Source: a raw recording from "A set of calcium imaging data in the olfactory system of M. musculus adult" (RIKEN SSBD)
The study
In vivo two-photon GCaMP imaging (variant not recorded) of sensory neuron cell bodies, their axon terminals in olfactory bulb glomeruli, and mitral/tufted cells. The collection compares activity during nasal airflow (natural breathing, artificial sniffing or continuous flow) and during odors at several dilutions.

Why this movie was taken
It is one of a series with benzaldehyde/ethyl hexanoate mixtures under periodic or continuous airflow. Here: mixture 'BZehx' 1:10000 (from the file label; proportions unknown), periodic airflow, about one artificial sniff per 0.6 s (inferred). Signal is from olfactory bulb mitral/tufted cells, probably dendrites in glomeruli (inferred). Both panels show the same 509 x 24 µm strip, 0.66 µm per pixel, enlarged 3x. Top: gray fluorescence, fixed contrast, lightly smoothed. Bottom: dF/F against the 41-46 s mean, 4 µm blur: black no change, red +30%, yellow +80%, white +150% or more, blue -25%, cyan -50%. 188 frames, 0.106 s apart, each the mean of 3 scans, covering 41.0-60.8 s of a 315 s recording. Odor onset about 48 s (first of six presentations) is inferred, not recorded; offset is not given. No motion or bleaching correction; detector offset not subtracted.

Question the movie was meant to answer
Does mitral/tufted calcium signal change around the inferred odor presentation, where along the strip, in which direction, and with what timing, including any relation to the sniff cycle?

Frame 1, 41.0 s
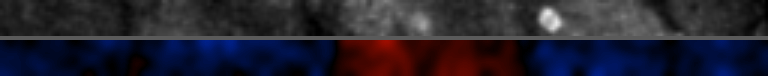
Mitral and tufted cells are the olfactory bulb's output neurons. Each sends a primary dendrite into a glomerulus, where its tuft receives glutamate from sensory axons that, in mice, nearly all express the same odorant receptor. Periglomerular and other local interneurons shape that drive by inhibition, so a glomerulus's output can rise or fall with odor. Airflow itself also matters: in other work, rhythmic air movement without odor is thought to drive sensory neurons at the sniff rhythm, at least partly through their mechanical sensitivity [PMC7378796]. This experiment will ask how a dilute benzaldehyde/ethyl hexanoate mixture changes the GCaMP calcium signal on top of that rhythm.

About 7 s before the inferred odor onset, the network is already active and uneven. A central territory roughly 125 µm wide, about one or two glomeruli, sits on average 5-10% above its own baseline mean, while tissue on both sides is about 5% below its mean. The abrupt borders suggest separate glomerular dendritic tufts, probably at different phases of the artificial sniff or fluctuating spontaneously; one frame cannot separate these. Dim gaps in the resting fluorescence probably mark interglomerular space. The compact bright body, about 15 µm across, could be a labelled soma, perhaps an external or other superficial tufted cell; its brightness reflects indicator content as well as calcium.

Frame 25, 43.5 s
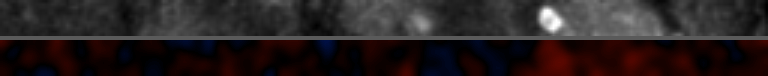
Before any added odor is expected, these output-neuron territories are already cycling, and not all together. The central territory falls from its raised state to about 10% below its mean within 0.4 s, barely recovers at 41.6 s, then peaks more and more strongly at 42.2, 42.8 and 43.3 s, the last two about 10% above its mean. These peaks fall about 0.6 s apart, the inferred sniff interval. The tuft beside the compact body does roughly the opposite: it is about 10-15% low at 41.5, 42.2, 42.7 and 43.3 s and some 10% up between, as at 43.1 s, and it is now starting a fresh rise. The large flank on the other side of the centre follows the same timing as this tuft. Such regular reversals, over whole territories with fixed borders, favour the earlier idea of different phases over independent spontaneous fluctuation.

Probably airflow-driven sensory input excites some tufts at one point in the sniff, while periglomerular inhibition or weaker input delays or suppresses others. The compact body brightens with the tissue beside it, so it may be a cell belonging to that glomerulus. Beyond the dim gap, the far territory rose more strongly at 41.8 s, suggesting a separate unit.

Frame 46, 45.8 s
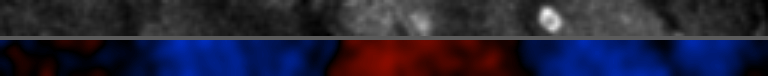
The output-neuron territories are now clearly split into two groups that alternate with the airflow rhythm, still before any added odor is expected. The central territory is high at 44.0, 44.6 and 45.8 s, at multiples of about 0.6 s and in step with its 41.0 s peak. The large territories on either side do the reverse, high at 44.3 and 45.4 s and low when the centre is high. This makes stable phase preference much likelier than spontaneous fluctuation, although uncorrected tissue motion at the same rhythm could add to it.

Each group probably follows its glomerulus's receptor input and local inhibition, so that one fires early and the other late in the sniff. The compact body keeps step with its neighbouring tuft, and its dim centre fits a nucleus excluding GCaMP, strengthening the soma reading. The far territory beyond the gap stays near baseline at 45.4 s while its neighbour rises, supporting a separate unit, and the opposite end of the strip is only weakly modulated.

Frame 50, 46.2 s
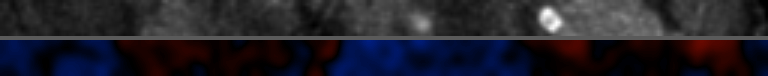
Within a single airflow cycle, and still before the expected odor, the output-neuron groups hand activity over in sequence. The flanking territories climb first, from about 10-12% below their mean at 45.8 s to near it at 45.9 s, while the centre is still raised. They peak around 46.0-46.1 s, about 10% up, as the centre sinks, then fade by 46.2 s with the centre still low. The alternation is therefore offset rather than perfectly opposite, which suggests that glomeruli differ in input latency and local inhibition. Low values need not mean inhibition, since the reference averages over cycling activity; calcium may simply be clearing between bursts.

The compact body rises with its neighbouring tuft by 46.0 s. The territory beyond the gap climbs more slowly but turns up and peaks in the same frames as the tuft, so this cycle shows no clear lag between them; its separateness rests on the dim gap and on its independent changes in strength. The opposite end also dips slightly, by about 5%, at 46.2 s. The body moves by much less than a micrometre over the cycle, arguing against large lateral motion, though not axial motion.

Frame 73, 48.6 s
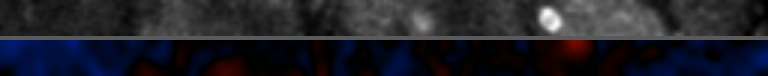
The output neurons are still following the airflow rhythm, and no clear odor response has appeared by 0.6 s after the inferred onset. The central territory peaks at about 47.0, 47.6 and 48.2 s, while its large neighbours dip. The neighbours peak between, at about 46.7, 47.2, 47.9 and 48.4 s, by roughly 10-15%. The last of these rises, at 48.4-48.5 s, is full-sized in both neighbours, with the centre about 5-7% low, so the alternation is intact right up to this point.

At 48.6 s all these territories sit near their means. The neighbours are falling and the centre is recovering, so this is the normal crossover between the two phases rather than a sign of odor input. A lag is plausible, since odor must reach the receptors and drive the glomeruli. The low end of the strip, about 6% down, resembles 46.2-46.3 s, so it needs no odor to explain it either.

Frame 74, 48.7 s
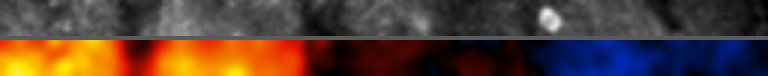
The mixture has probably now reached the receptors. Within one 0.1 s frame, output neurons in two adjacent territories jump from near or below their means to about 50-60% above on average, locally near 75%: the large flank on the side away from the compact body, and the previously weakly modulated end of the strip. This far exceeds the sniff-locked swings, and the fluorescence itself brightens. A weaker strip between them and the sharp edge against the centre suggest separate glomeruli, each driven by its own receptor input. The near-simultaneous jump fits a synchronous sensory volley, probably amplified by external tufted cells.

The two flanks, previously in step, have split. The tuft beside the compact body falls about 12% below its mean and the far territory about 8%, while the centre rises only slightly. At this sniff phase dips of that size are ordinary, so lateral inhibition is possible but not shown. The compact body stays in place, making lateral motion an unlikely cause.

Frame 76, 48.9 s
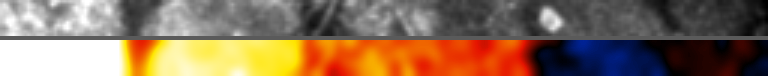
The odor response is now spreading between output-neuron groups in sequence, not all at once. Tufts at the end of the strip climb past +150% within 0.1 s, while the adjacent flank roughly doubles and then nearly levels off near +110%. The centre is only about 10% up at 48.8 s, when its usual sniff peak is due, then jumps by 48.9 s to about 40-50% above its mean across its whole width. Its main rise thus comes after its normal sniff peak, so the airflow rhythm alone does not set its timing; weaker receptor input or slower recruitment through the local circuit could delay it by about 0.2 s.

Thin processes brighten in the gap between flank and centre, then within the centre. They are probably dendrites filling with calcium, perhaps carrying spikes from responding cells.

The tuft beside the compact body stays about 8-12% low, with a sharp border against the centre. At 48.7-48.8 s that is an ordinary trough, but by 48.9 s it should be rising above its mean and is not. This is the first hint of suppression, through lost receptor drive or inhibition. The far territory edges just above its mean, within its ordinary range.

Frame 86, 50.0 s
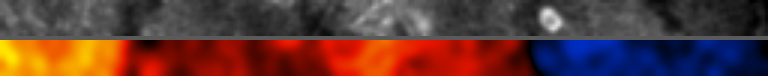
The odor drive comes in two waves. The flank away from the compact body peaks near +110% at 48.9 s, falls to about +45% by 49.3 s and recovers to near +100% at 49.6 s. The end of the strip does the same: its fluorescence dips at 49.3 s and returns at 49.5 s, although it stays near or above +150% throughout. The waves are about one 0.6 s cycle apart, so each may be a fresh receptor volley with an inhalation, or a pulse in the odor supply itself.

The centre lags, peaking near +75% at 49.1-49.2 s with its thin processes bright, then declines without a clear second peak, so its rhythm is blunted. The far territory reaches about +20% at 49.2 s and does not repeat.

The tuft beside the compact body keeps its airflow rhythm but on a lowered level. It turns up on time at 49.1 and 49.7 s, yet only to about 7-9% below its mean instead of some 12% above, and its troughs at 49.4 and 49.9 s reach about -28%, twice their usual depth. The body dims with it. This goes beyond missing odor excitation and points to suppression, through reduced receptor drive or lateral inhibition; in other work, calcium suppression in these cells nearly always accompanied reduced glutamate input [PMC8059884]. By 50.0 s the flank and end have dropped steeply, which could be a trough, adaptation or odor ending.

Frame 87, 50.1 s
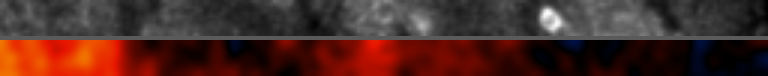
The odor-driven pattern is now relaxing in both directions: responding output neurons lose calcium while the low tuft recovers. In 0.1 s the end of the strip falls from near +60% to about +40%, the neighbouring flank drops from about +15% to near its mean, and the centre weakens to about +10-15% as its thin processes dim. The tuft beside the compact body climbs from about 12% low to its mean, and the body brightens with it.

That tuft reached only a reduced peak, still below its mean, in the last cycle but is now back at its mean while still climbing, near its usual sniff phase and about as fast as at 45.8-45.9 s. Its suppression has therefore probably eased, letting airflow drive it fully again. The flank, due for its own next rise, has not yet turned up, so a simple trough looks less likely than fading odor or adaptation. The end's remaining elevation could be persistent drive or slow calcium and GCaMP decay. The next cycle should help decide.

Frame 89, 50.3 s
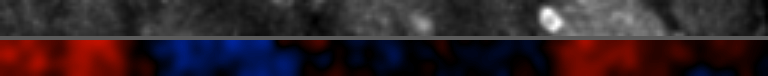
The output neurons driven by odor have now lost that drive, while airflow still reaches the bulb. The tuft beside the compact body climbs to about 10% above its mean by 50.2 s and stays there, at its usual sniff phase and within its ordinary range, so its suppression has lifted without a clear rebound.

The flank away from the body is due to be about 8% up at this phase too, yet it sinks to about 7% below its mean. This argues against a simple trough. Odor ending alone should restore its airflow response, so something probably holds it down: lingering granule or periglomerular inhibition, afterhyperpolarization following strong firing, or adapted receptor neurons. Calcium alone cannot separate these.

The end of the strip keeps shrinking in progressively smaller steps, from about +40% to +15%, as expected if calcium and GCaMP signal are decaying without a fresh volley. The centre falls to or slightly below its mean, which is normal for this phase.

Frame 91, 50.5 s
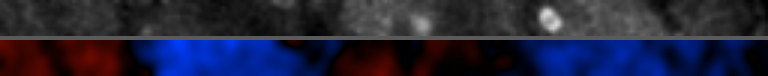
The airflow rhythm continues in the tuft beside the compact body while the strongly driven flank stays depressed. That tuft drops from about 10% above its mean to near it at 50.4 s, then to about 12% below. The body dims with it, and parts of the centre edge up by a few percent. This is the old alternation at its usual phase, though weak in the centre, so the tuft's fall is probably calcium clearing between bursts, not renewed odor suppression. The far territory also slips slightly below its mean.

The flank away from the body sinks further, to about 17% below its mean. A trough is due here, but the flank skipped its preceding rise, so the depression probably combines normal clearing with lingering inhibition, afterhyperpolarization or weakened receptor input.

The end of the strip still holds roughly +7%. Because the tuft lost some 23 points in 0.2 s, indicator kinetics alone explain this slower tail less well; residual firing or a larger calcium load may contribute.

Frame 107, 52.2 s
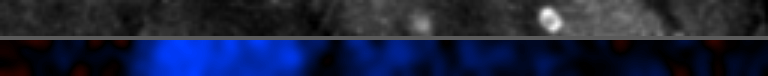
Airflow keeps driving the tuft beside the compact body, while the strongly odor-driven flank stays low. That tuft peaks about 10-15% above its mean at 50.9, 51.4 and 52.0 s, one 0.6 s cycle apart, and dips between, with the body brightening and dimming alongside.

The flank sinks from about 16% to 25% or more below its mean over nearly three cycles, and its airflow swings shrink to about a third of their earlier size. A depression that is still deepening more than 1 s after the odor response faded makes a brief afterhyperpolarization less likely alone and favours adapted receptor input, prolonged inhibition or lingering odor. The end's return to near its mean argues against uniform bleaching.

The centre also sits slightly low, about 5% on average, and its peaks only reach its mean, so its rhythm is weakened too. The far territory is up at 51.9 s before its neighbouring tuft and exceeds it at 52.0 s, so it remains a separate unit whose strength varies from cycle to cycle.

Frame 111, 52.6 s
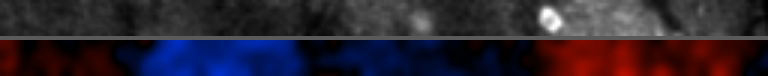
The airflow rhythm has returned to the centre, and the depressed flank shows its first clear upturn. The centre swings from about 9% below its mean to some 6% above at 52.3-52.4 s, then falls back as the tuft beside the compact body rises from about 12% low to 13% high by 52.6 s. Both match their pre-odor phases in the 0.6 s cycle, so sequential sniff drive has survived the odor and the centre's blunting has eased. The end of the strip rises with the centre, by about 9%.

The flank eases from near -28% at 52.3 s to about -13% as the tuft climbs, its usual phase. This swing is close to its pre-odor size, so airflow input probably still reaches the flank on a lowered calcium baseline, as receptor adaptation or inhibition wanes. One cycle cannot separate recovery from a residual oscillation.

The far territory nears its mean slightly before the tuft, then peaks with it at a similar level.

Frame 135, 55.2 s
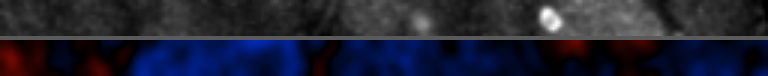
Airflow is driving most of these output neurons, and the flank that responded strongly to odor is slowly recovering. Its calcium now rises once per 0.6 s cycle, in step with the tuft beside the compact body as before odor. Its peaks climb from about 13% below its mean at 52.8 s to 9% at 53.8 and 54.5 s and 7% at 55.1 s, while its troughs still reach 20-24% below at 54.1 and 54.8 s. Over whole cycles it averages about 14% low, against just over 20% at 51.6-52.8 s. Airflow input has therefore returned on a baseline that is lifting gradually, as expected if adapted receptor input or prolonged inhibition is waning about 7 s after the inferred onset.

The tuft still cycles regularly, about 10% either side of its mean. The centre peaks when that tuft is low, but only a few percent above its mean, so its rhythm stays weaker than before odor.

The far territory is slightly low at 53.9 and 55.2 s while the tuft is raised or near its mean. It skips or weakens some cycles rather than keeping a different phase, consistent with separate glomerular input.

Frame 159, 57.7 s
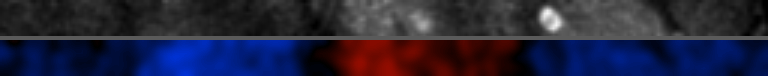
Airflow is again producing strong alternation among these output neurons, about 9-10 s after the inferred odor onset. By 57.7 s the centre reaches roughly 6-12% above its mean, close to its 41.0 s peak and near its pre-odor phase, while the tuft beside the compact body and the far territory are about 10% low. The centre's rhythm has therefore regained its earlier strength, at least in this cycle.

The flank that responded strongly to odor continues to recover. It peaks every cycle with the tuft, as it did before odor, and reaches its mean at 56.3 and 57.4 s; its troughs, about 14-17% low, are also shallower than at 54-55 s. Its swing is about two-thirds of its original size and its average is still about 8-10% low, which suggests a nearly restored airflow drive with some remaining inhibition or lowered tonic input.

The far territory peaks strongly with the tuft at 56.3 s and stays up about 0.1 s longer, so it is still falling at 56.5 s when the tuft is already low; a cycle later it barely responds. Its burst size and duration vary, but this gives no sign of an earlier phase.

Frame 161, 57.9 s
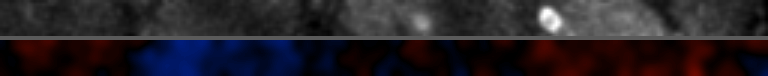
The airflow-driven handoff between output-neuron groups is running again, much as it did at 45.8-46.1 s before odor. The centre falls from about 6-12% above its mean at 57.7 s to near it by 57.9 s, probably as calcium clears after its burst. Over the same 0.2 s, the tuft beside the compact body climbs from about 10% low to some 4% above, most of it in the last 0.1 s, and the body brightens with it.

The end of the strip turns up first, already near its mean at 57.8 s while the tuft is still low. The far territory rises together with the tuft.

The flank that responded strongly to odor is still at about -14% at 57.8 s, then eases to about -7%. Its upturn supports returned airflow drive on a still-lowered baseline. It starts within about a frame of the tuft's, so its phase is essentially the pre-odor one.

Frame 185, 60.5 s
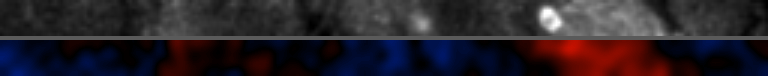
Airflow-driven excitation has nearly recovered in the flank that responded strongly to odor, about 12 s after the inferred onset. Its output neurons come within about 1-2% of their mean at the peak of each cycle from 58.1 s and slightly exceed it, by about 2%, at 60.5 s, always when the tuft beside the compact body is raised, its pre-odor phase. Its troughs reach about 12-16% low, against about 10% before odor, so the swing is roughly two-thirds of its old size on a baseline some 7% below the old one. Receptor adaptation or prolonged inhibition is probably waning; the regained peaks also argue against bleaching as the main cause of the depression.

The centre rises about 10% at 58.4 and 60.1 s while that tuft is low, then falls about 5% below its mean as the tuft climbs by 60.5 s to about +13%, so the alternation has outlasted the odor. The far territory exceeds the tuft at 59.2 s but stays slightly low at 60.5 s, again suggesting separate glomerular input.

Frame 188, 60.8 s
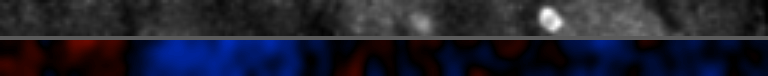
The output neurons close one airflow cycle, their tufts emptying of calcium nearly together, about 13 s after the inferred odor onset. The far territory, which barely rose this time, is lowest first, about 8% low at 60.6 s and 12% at 60.7 s. The tuft beside the compact body falls from about +13% to its mean, then to about 12% low at 60.7 s, probably as calcium clears after its burst. The centre recovers only to just above its mean, so its rhythm is still uneven from cycle to cycle.

The flank that responded strongly to odor slides from slightly raised to about 11% low and stays there at 60.8 s, while the tuft is already easing upward and the end of the strip is a few percent above its mean. One frame of difference is too little to show that the flank now turns up later. Its peaks have recovered and its troughs are only slightly deeper than before odor, so the depression has mostly lifted, leaving a slightly lowered baseline, probably from weakened tonic input or lingering inhibition. The odor thus left a slow, local change within a surviving sniff rhythm, though one presentation cannot show that it is reproducible.

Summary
Mitral and tufted cells collect receptor-specific input in glomerular tufts, where local interneurons shape their output. From 41 to 48.6 s, neighbouring territories, probably separate glomeruli, already cycle with the inferred 0.6 s airflow, by roughly 5-12% either side of their means. The centre peaks about 0.25 s away from the tuft beside the compact body and the large flank, which rise together.

At 48.7 s the end of the strip and the adjacent flank jump by 50-60%; the end soon passes +150% and the flank reaches about +110%. The centre joins at 48.9 s and peaks near +75% at 49.1-49.2 s. Flank and end dip at 49.3 s and peak again near 49.5-49.6 s. The tuft beside the compact body instead keeps its rhythm on a lowered level, peaking 7-9% below its mean with troughs near -28%.

By 50.3 s the excitation has largely faded and the tuft has recovered. The flank then falls to 25% or more below its mean by 51.8-52.3 s and recovers gradually: its 0.6 s swings return from 52.6 s, its peaks reach its mean from 56.3 s, and by 60.8 s it averages only about 7% low. Elsewhere the sniff rhythm survives, weaker in the centre at first.

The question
Largely answered for this presentation. Calcium clearly rises at 48.7-48.9 s, about 0.7-0.9 s after inferred onset, far beyond the earlier sniff swings. The rise covers the end of the strip, the adjacent flank and, about 0.2 s later, the centre; it fades by 50.0-50.3 s, with a small tail at the end. The tuft beside the compact body is suppressed from about 48.9 to 50.0 s, by some 15% on average. The far territory shows one modest rise (+20% at 49.2 s). The flank is then depressed for many seconds.

Companion recordings of the same strip help. Under continuous airflow the 0.6 s cycling is nearly absent, so it depends on pulsed airflow; lateral tissue motion here is only about 0.1 µm at that rhythm. The end and flank still respond, still in two waves, and the centre still follows about 0.2 s later. Neither the second wave nor the centre's delay therefore requires a sniff. The tuft's suppression disappears under continuous flow and the flank's later depression shrinks to about 3-7%, so both depend largely on airflow-driven activity. A second periodic-airflow recording with a related mixture repeats the excitation, the tuft's suppression and the flank's slow depression, with a weaker centre response. Airflow and odor valve were not recorded and axial motion was not corrected, so true latency and cause remain open.

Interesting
1. The flank is depressed after strong excitation, while the even more strongly excited end is not. Response size alone therefore does not explain it. The end cycles little with airflow before odor, so the depression may be a temporary loss of airflow-driven firing, through adapted receptor input or prolonged inhibition. I am confident of the local drop, given stable neighbours and its repetition, but not of its cause. Imaging receptor terminals and output dendrites together across all six presentations, with and without local GABA block, would help.

2. Before odor, the two flanks share a sniff phase, yet odor excites one and suppresses the other. Airflow phase may thus not predict odor tuning. Moderate confidence. Lateral inhibition is one explanation, but in other work calcium suppression in these cells nearly always accompanied reduced glutamate input [PMC8059884], so odor may instead lower the receptor drive to that glomerulus. Test single components, several dilutions and a recorded airflow signal, imaging glutamate at the tuft and silencing periglomerular cells.

3. The compact body follows its neighbouring tuft, including its suppression and recovery, and may be an external or superficial tufted cell of that glomerulus, although it looks larger than the roughly 9-10 µm typical of these cells in other work [PMC6096045]. Low to moderate confidence, since its absolute signal changes are not much larger than those of the adjacent neuropil, which could contaminate it. Trace its dendrite in a z-stack, subtract neuropil and record from it directly.

